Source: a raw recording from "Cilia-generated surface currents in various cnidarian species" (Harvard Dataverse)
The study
The collection was made to examine whether and how water moves along the body surface of live cnidarians, and the possible role of cilia. It spans corals, anemones, corallimorpharians, zoanthids, octocorals, hydrozoans, scyphozoans, cubozoans and a staurozoan, usually with three specimens or colonies per species. No treatments or controls are recorded.

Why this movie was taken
It is one of three Alcyonium recordings. Alcyonium is a soft octocoral, a fleshy colony of eight-tentacled polyps. A concentrated suspension of fluorescent beads (63-75 µm) was applied as a tracer; when is not recorded. This is magnified colour video under red fluorescence lighting. Beads are bright dots, clumps or clouds, and discs when out of focus; other tints depend on the lighting. No tissue stain is recorded and cilia are not labelled. Orientation and µm/pixel are unknown, and glow enlarges beads. The excerpt, chosen for a steady view, covers 79.0 to 108.9 s of a 154 s video: 300 frames, 0.1001 s apart (one in three kept), shrunk 2.25x. Beads can also move by sinking, leftover flow or animal movement, and can stick in mucus; whole-view shifts and focus or brightness changes may come from the camera or operator.

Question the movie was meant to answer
Do beads move relative to the colony surface, and if so where, in what direction and how fast?

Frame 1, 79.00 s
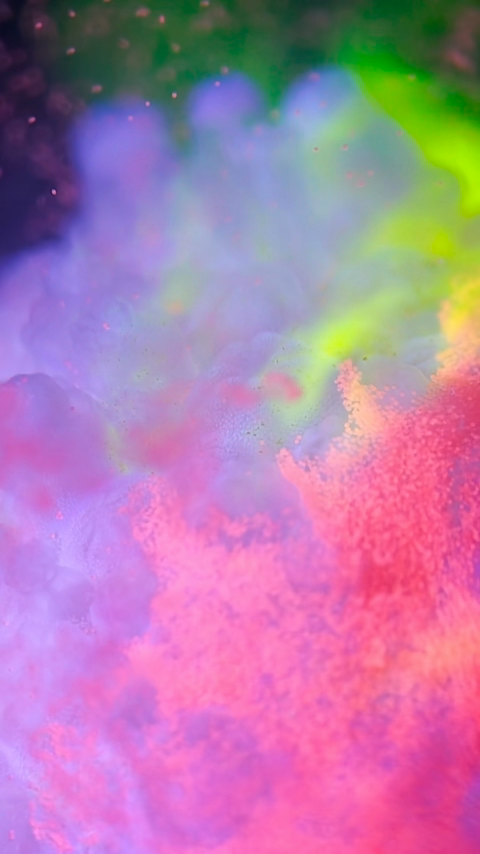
This Alcyonium colony is a shared fleshy body, its coenenchyme: jelly-like mesoglea stiffened by calcareous sclerites, threaded by canals and covered by a thin epidermis. Eight-tentacled polyps normally extend from it to catch food. In octocorals generally, a ciliated groove in each polyp's pharynx, the siphonoglyph, drives water into the shared cavity, while mucus traps particles. In stony corals, epidermal cilia also sweep water and mucus along the outer surface, clearing sediment and thinning the stagnant layer that limits gas exchange. Whether Alcyonium moves water over its surface in this way is what the beads are meant to test.

The colony now carries a heavy bead load. A dense, granular carpet with ragged edges covers much of the nearer tissue, while the rounded lobes behind are largely bare, with only isolated beads over them and others in the surrounding water. I cannot make out expanded tentacle crowns; the polyps may be withdrawn, perhaps in response to handling or bead loading, but much of the colony is out of focus. The carpet probably reflects where beads were poured and settled or stuck in mucus. One frame cannot show transport: cilia would be implicated by sustained, directed travel close to the tissue, distinct from sinking or drift in the open water.

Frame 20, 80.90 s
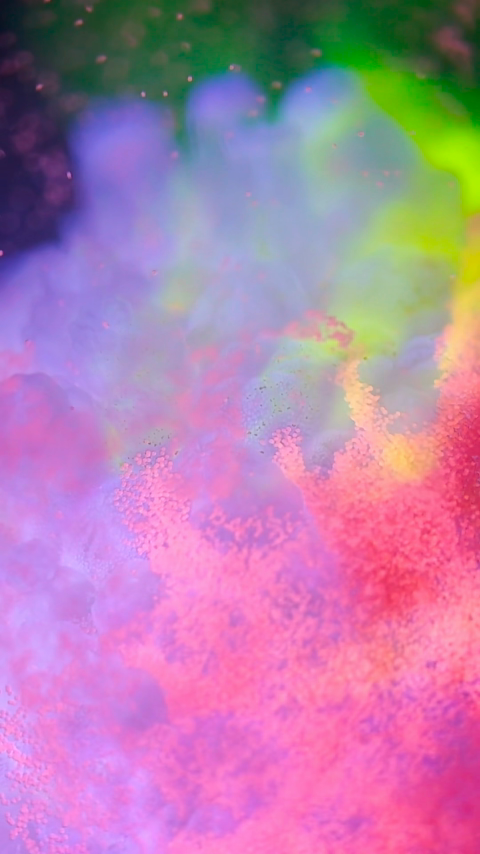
Water over the colony is carrying loose beads past tissue that stays put. A clump lying over the tissue just beyond the carpet travels steadily in one direction, obliquely toward the distal lobes and the nearest bead ridge, covering roughly ten apparent bead widths in 1.9 s. The lobes and that ridge's tip hold position, so neither camera shift nor colony contraction explains this. The clump also sharpens into separate beads while nearer tissue sharpens too, so the focus changed, though the clump may have moved in depth as well.

Isolated beads beyond the lobes drift mostly distally and a little sideways, three to four bead widths. That broadly shared heading leaves residual bulk flow as a strong explanation; ciliary pumping could add to it, but the clump's height above the epidermis is unknown. With orientation unrecorded, sinking also remains possible.

The carpet is not fixed either. Its thick part beside the rounded mound shears distally by about three to five bead widths, so many of its beads are probably a suspension still settling, while its thinner edge over the mound barely moves, perhaps held by mucus or slow near-surface water. I see no clear polyp extension or withdrawal.

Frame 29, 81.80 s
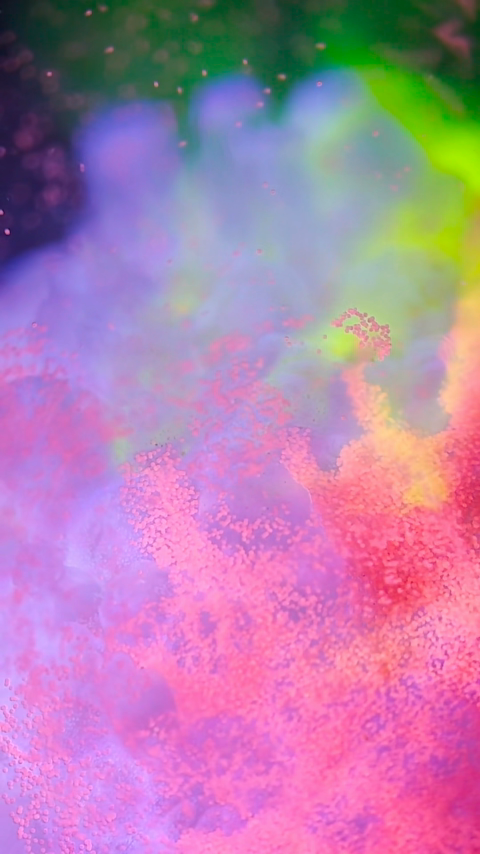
The water over the colony keeps carrying the loose clump at nearly its earlier pace. Relative to the lobes, which shift slightly with the whole view, it crosses roughly four to five apparent bead widths in 0.9 s and passes beyond the tip of the bead ridge. Its leading end now curves around into an arc, hinting at turning flow beside the ridge.

Focus suggests the clump is suspended: its beads sharpen together with the nearest part of the carpet while the ridge tip and dark specks on the tissue beneath it blur, so it lies at a different depth, probably above the epidermis. Cilia reach only micrometres from the cells, so they could move it only indirectly, by driving the overlying water.

Beads beyond the lobes drift more slowly and more distally. Differing headings make sinking alone unlikely and fit sheared or eddying water, whether leftover flow or ciliary pumping. The thick part of the carpet still creeps the same way by about one or two bead widths, the rest stays in place, and I see no polyp movement.

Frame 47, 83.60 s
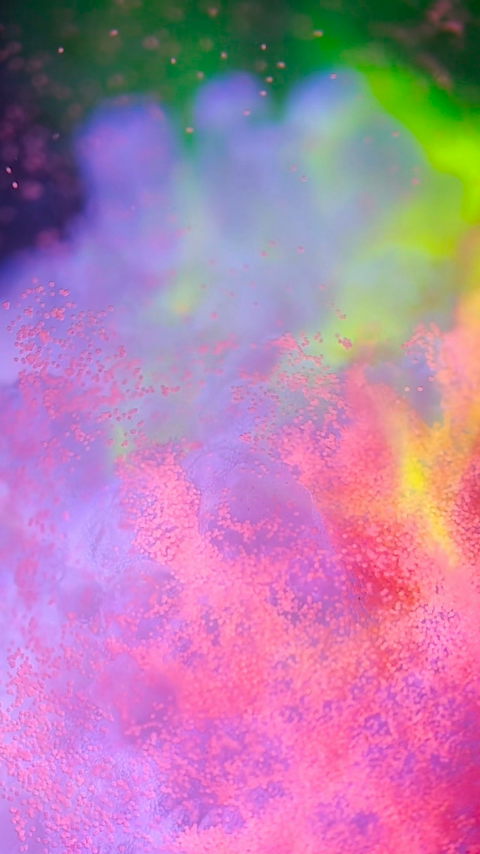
Water over this part of the colony is now dragging whole sheets of beads, not just one clump. A loose cloud over the bare tissue sweeps sideways toward the bead ridges by roughly ten apparent bead widths in 1.8 s, and the notch between two ridges fills in. Farther along the flank a second sheet streams obliquely distally at about 3.5 bead widths per second. The carpet's distal ridges move with the flow by one to three bead widths, so at least part of them is probably suspended above the epidermis.

The flow bends. The original clump slows, curves toward the nearer carpet and breaks up beside the neighbouring bead bank. Isolated beads past the lobes still drift distally. This looks like a sheared, turning current deflected by the colony's relief. A bright streak lengthening across the bead mass is no tracer of it: beads under the streak move distally while it extends the opposite way, as moving light would.

Beads on the nearby rounded mound barely move, and its thin tissue edge holds its shape, so contraction is unlikely there. Mucus or slow near-surface water could hold those beads. Gaps of bare tissue now visible in the nearest carpet mostly reflect sharper focus. Residual flow or collective ciliary pumping could drive the moving sheets; neither is resolved.

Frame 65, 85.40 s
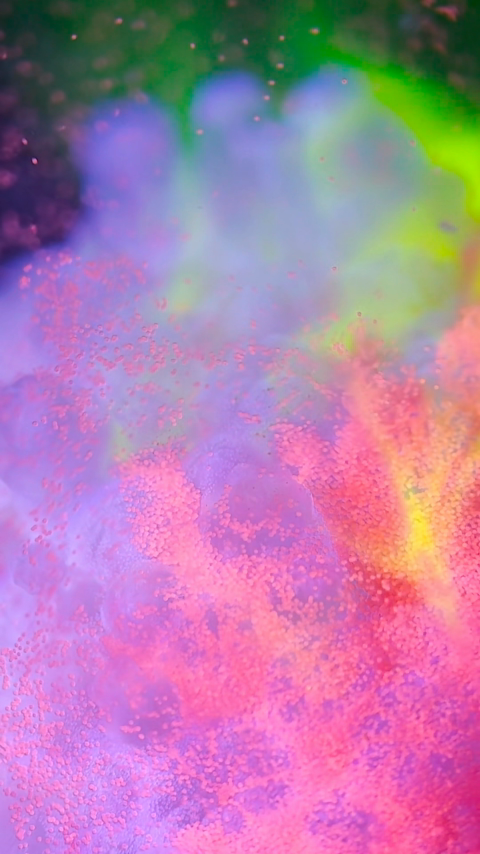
The current over the colony keeps sweeping sideways, now gathering loose beads against and past the bead ridge instead of spreading them evenly. Loose beads over bare tissue travel about seven apparent bead widths in 1.8 s, slowing by roughly a quarter, then thin and blur at the ridge tip, probably by changing depth or passing behind it. The bank across the notch shifts the same way.

The stream has a branching path. Along the open flank most beads run obliquely distally, while those nearest the ridge travel sideways and slightly back toward the nearer carpet. In the water beyond the lobes all drift distally, but they fan out: beads past the nearest lobe move sideways away from the colony, and those past the farther lobes move sideways the other way. That fits one broad current splitting around the colony's relief, as residual bulk flow would; ciliary pumping could contribute but would need to move water well above the epidermis.

The lobes keep their shape and most beads on the near mound and nearer carpet stay put, so tissue contraction is unlikely to drive this. No polyps visibly extend.

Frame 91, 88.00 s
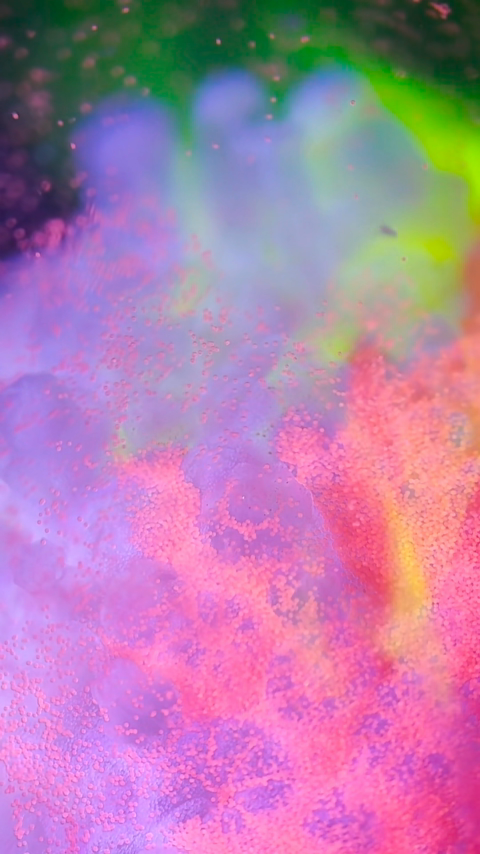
Water is carrying a loose bead sheet up the colony's flank toward the base of one distal lobe. The sheet's leading margin advances distally by roughly eight apparent bead widths in 2.6 s, with a sideways component, and its beads slow by about a third as they climb. As it spreads, it blurs and leaves the tissue behind it more sparsely covered. Some beads now stand beyond the tissue outline in open water, so at least part of the sheet is probably suspended rather than riding on epidermis or attached mucus.

Nearby isolated beads move on a similar oblique heading, about six bead widths, while the lobes stay still. That shared, slowing motion favours bulk flow around the colony. Cilia might help drive it, but no surface-bound stream is visible. Farther across, a dark particle travels the opposite way, then curves back, consistent with a local eddy or with a small animal swimming.

On the near mound, an arc of beads persists with no net loss, as expected if mucus, friction or slow near-surface water retains them. No polyp response is visible.

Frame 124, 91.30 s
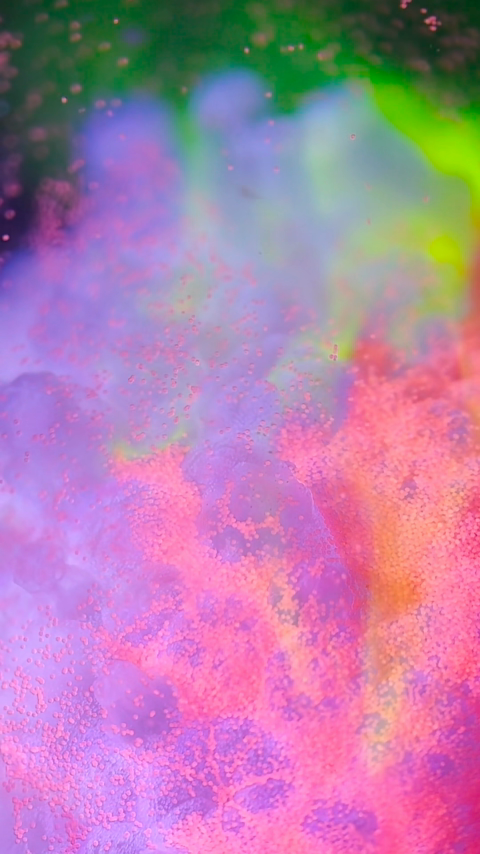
One distal lobe, the farthest along the row, suddenly pulls back. From about 89.9 s its tip drops toward the colony by roughly two apparent bead widths, most of it within the first second, then continues slowly. Its two neighbours do not follow, so neither camera shift nor focus explains it. Such a fast local pull suggests muscle, perhaps a polyp or polyp-bearing lobe withdrawing, although bending away from view is possible. Beads that lay over its tip are left hanging in open water, so they were suspended, not stuck. A dark swimmer crosses in front of that lobe's base about a second earlier; whether it touched the tissue cannot be seen.

Beside the nearest lobe, loose beads rise four to five bead widths while rolling from a flat sheet into a rounded plume. Those over the lobe's face advance distally and blur, yet isolated beads over the other lobes drift slowly back toward the near carpet. Such opposed, depth-dependent motion suggests sheared residual flow; any ciliary contribution remains unresolved. Much of this motion began before the lobe moved, so the withdrawal did not start it.

On the near carpet and mound, beads hardly shift. A patch of light slides along the trough, but the beads it crosses stay put.

The dark particle veers and changes pace against neighbouring beads, so an eddy explanation now looks less likely than a small swimmer.

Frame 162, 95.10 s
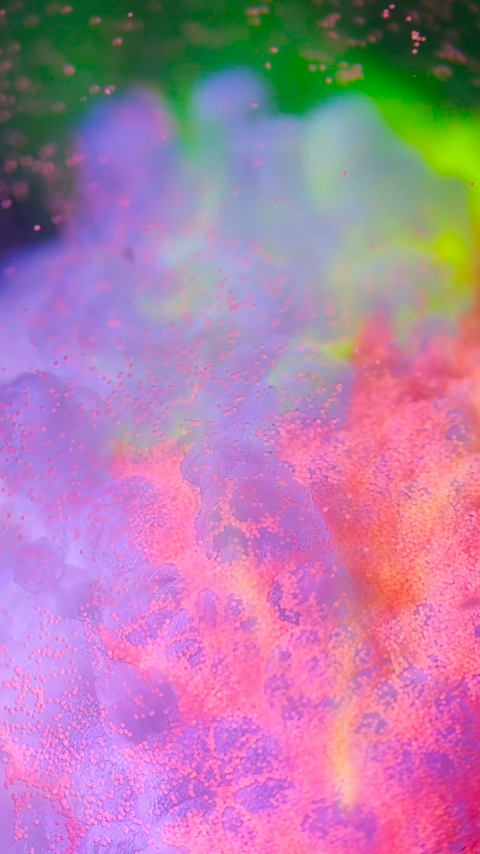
The farthest distal lobe goes on withdrawing, now slowly: its tip retreats by roughly another one to two apparent bead widths and the cleft beside its neighbour widens, while the neighbouring lobes hold. The bead cluster that had lain over its tip stays in the water and drifts distally.

The water beside the nearest lobe is dispersing its bead plume rather than holding it in a closed eddy. The compact plume unfolds within about two seconds, then thins into separate, defocused beads, while those over the lobe's face continue distally and gather toward its tip. One sharper bead crosses sideways by about five apparent bead widths in 3.8 s, slowing steadily, whereas another over the withdrawing lobe drifts back by a similar distance. Sheared flow still fits; my "turning over" picture would need a more complete circulation than this.

Across the flank the stream toward the mound keeps its heading but has fallen to about a third of its early speed, as residual flow losing momentum should. On the nearer carpet, beads and the rounded patches of bare tissue between them stay almost fixed, and the mound's bead arc persists. No steady surface-bound stream is resolved and no polyp extends.

The dark particle loops proximally, then turns back distally at an uneven pace unlike nearby beads, strengthening the small-swimmer reading. A similar one appears over the far carpet.

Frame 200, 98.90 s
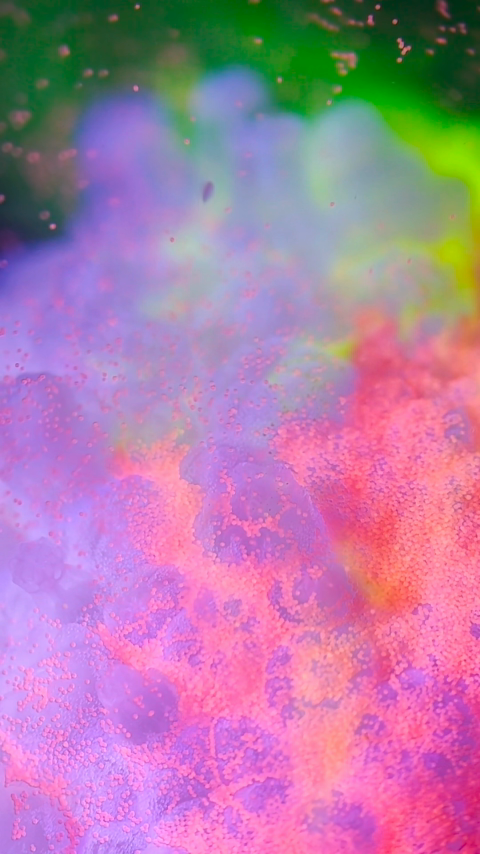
The current around the colony is slowing. An isolated bead near the nearest lobe's base crosses about two apparent bead widths in 3.8 s, and its last steps are less than half as long as its first; beads streaming across the flank toward the mound slow by about as much, and beads beyond the lobes also slow. Such widespread fading fits residual flow losing momentum better than steady ciliary pumping, although a change in depth could also slow a bead. The cloud on the lobe's face slips past its tip into the water of the cleft, while a bead over the next lobe still drifts back, so shear persists.

The farthest lobe, which had pulled back, stays withdrawn and shrinks slightly further.

The dark body eases distally, darts back and sideways, then turns distally past slow beads. It sharpens into an elongate shape about three bead widths long, making a small swimmer, perhaps a crustacean, the best reading.

On the carpet, beads barely stir around rounded, lobed patches that hold their positions. These are possibly withdrawn polyps; none visibly opens, and no surface-bound stream is resolved.

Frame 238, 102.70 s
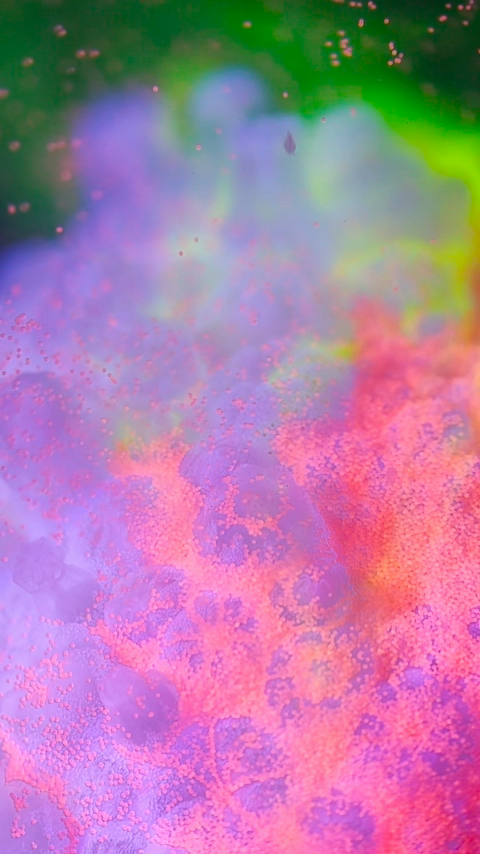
Water over the colony keeps losing speed but still slides in opposing layers. The sharp bead near the nearest lobe's base almost stalls, creeping only about one apparent bead width in 3.8 s, and the stream crossing the flank slows with it. A blurrier neighbour at another depth instead moves steadily two to three bead widths the other way, out from the colony, so the fading is not uniform and weak shear remains. Over the cleft beside that lobe, a bead keeps backing toward the near carpet as its sideways drift fades, so sinking or return flow could now be carrying it.

Such depth-dependent drift fits a weak, decaying residual eddy. Cilia could add to it, but no surface-bound stream is resolved. On the flank, a loose bead cluster gathers and creeps onward, whereas the mound's arc and the carpet patches hold, as mucus or slow near-surface water would allow. The farthest lobe stays withdrawn.

The dark swimmer hurries distally and across the lobes, then turns back and slows, independently of nearby beads. No polyp visibly opens.

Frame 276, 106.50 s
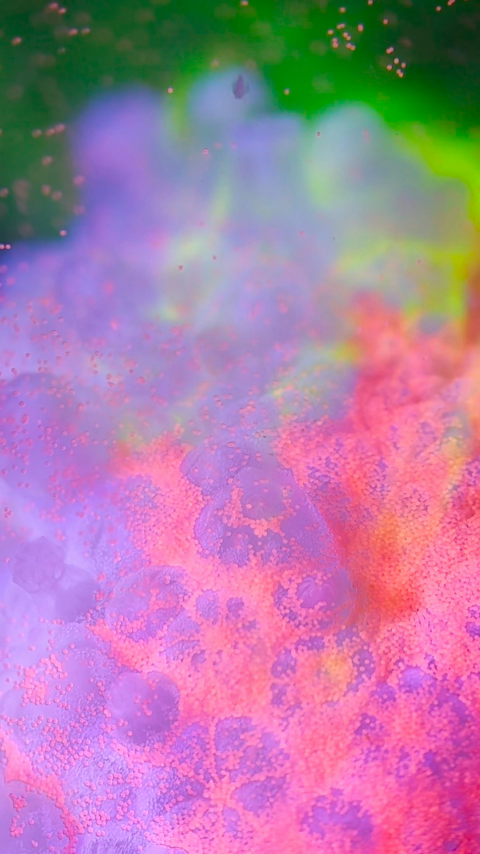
Over the flank the water has almost run down, while beside the distal lobes it still shears. Beads crossing the flank now make well under half a bead width per second, about a tenth of their early pace, and the sharp bead near the lobe's base moves less than half a bead width in 3.8 s. Yet two beads off the colony's edge pass each other: one moves toward the lobe by about five apparent bead widths, the other outward by about four, both drifting distally. They probably occupy different depths. A stream driven steadily by surface cilia should not fade near the tissue while open water keeps moving, so residual circulation fits better, perhaps helped off the edge by convection from warm lights.

Near the lobes' bases, two neighbouring beads separate, one drifting almost straight back and the other also sideways. Sinking alone would not explain that.

The rounded carpet patches persist, some with bead-filled creases radiating from a bead-filled centre, as withdrawn polyps might show; none opens. The farthest lobe remains pulled back. The swimmer dips back, pauses, then heads distally and crosses a lobe tip.

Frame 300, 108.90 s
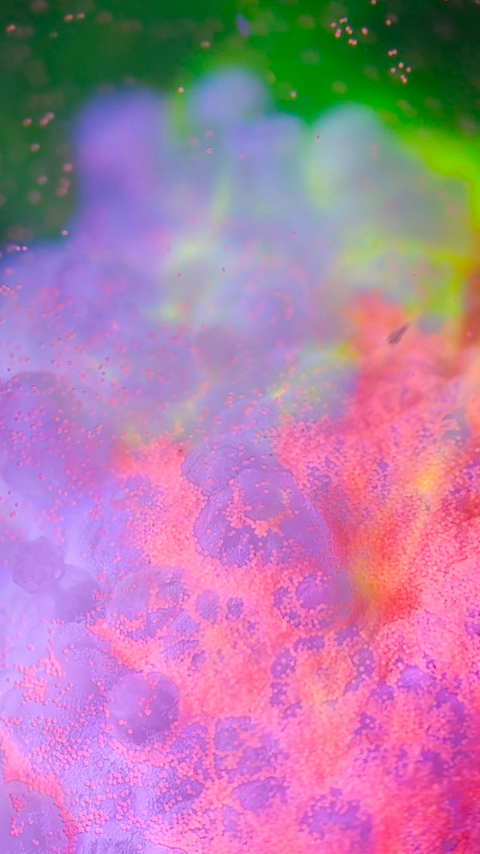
Small animals are swimming freely around the colony, and there are at least two of them. As one leaves the lobe tip and heads distally into open water, a second enters over the far carpet and works inward across the bead-laden tissue, swinging its elongate body around as it goes. They could be small crustaceans; each stirs the water locally, but neither visibly drags a trail of beads.

The water's own motion is now modest and still uneven. Two isolated beads over the flank beyond the carpet drift back toward it, one by about two to three apparent bead widths in 2.4 s and the other less, while a bead over a distal lobe hardly moves. Weak residual circulation fits, with sinking possibly contributing to the backward drift.

The lobed carpet patches and their bead-filled creases persist, and no polyp opens, so mucus, friction or slow near-surface water probably retains the beads. By the end of this excerpt, transport is clear in loose and suspended beads, but cilia-driven surface flow is neither demonstrated nor excluded.

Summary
This Alcyonium colony is a fleshy mass of tissue that presents lobes, mounds and creases to the surrounding water. That relief appeared to bend the flow and decide where beads collected. At 79.0-81.8 s water carried a loose clump past stationary lobes at about five apparent bead widths per second, while the thick part of the carpet sheared distally and settled. By 83.6 s whole bead sheets were sweeping across the flank. A sheet spread distally by 88.0 s and rolled into a plume at 91.3 s, which had dispersed by 95.1 s. From 89.9 s the farthest distal lobe abruptly pulled back, by about two bead widths within 1.5 s and nearly five by 98.9 s, while the other lobes held; it did not re-extend. Flow across the flank decayed about tenfold by 106.5 s, though beads off the edge still passed in opposite directions. Carpet and mound beads stayed nearly fixed after about 88 s; mucus, friction or slow near-surface water probably held them. No polyp visibly opened. Decaying residual circulation best fits the loose beads, with sinking and collective ciliary pumping as possible contributors.

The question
Partly. Beads clearly move relative to the colony. Loose beads over the flank travel sideways and obliquely distally (79.0-88.0 s), some spreading up toward a lobe (88.0-91.3 s); beads beyond the lobes drift distally and fan out. Later, headings diverge between neighbouring beads (102.7-106.5 s). Taking each bead as 63-75 µm, early speeds are roughly 0.25-0.35 mm/s and later ones about 0.02-0.1 mm/s; glow and missing calibration make these rough minima. Flank speed falls smoothly, by a factor of about 2.7 every 11-16 s, as leftover flow would. Nearer carpet beads hardly move after 88 s; a bright patch sliding along the trough is light, not beads. The movie does not show that cilia drive any of this: bead height is unknown, no steady surface-bound stream is resolved, and there is no control. In the stony coral Porites, ciliary vortices were only 0.2-0.5 mm across (PMC7200650); vortices that small, close to the tissue, could be missed in this view.

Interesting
First, a single lobe withdraws quickly (89.9-98.9 s). The movement is clear; that it is muscular withdrawal of a polyp or polyp-bearing lobe, rather than bending out of view, is likely but unproven. A swimmer crossed before its base about a second earlier, which may be coincidence. Filming touched and untouched lobes in focus would test it.

Second, rounded, lobed patches stand out in the carpet, and at least one has bead-filled grooves radiating from a bead-filled centre. They look progressively clearer before about 85 s mainly because focus improved; their bead cover then changes little. Withdrawn polyps are the best reading, and similar discs with bead-filled centres occur in colony #1. Filming until polyps reopen would confirm it; cilia-arrested colonies would show whether cilia or gravity fill the grooves.

Third, at least two elongate animals swim around the colony (from 85.4 s, and most clearly at 98.9 and 107.5-108.9 s), turning independently of beads. One has a dark, eye-like spot at one end. I am confident they are animals; small crustaceans, perhaps associates, are a guess. Collecting them, and repeating without them, would show their identity and any effect on flow or withdrawal.

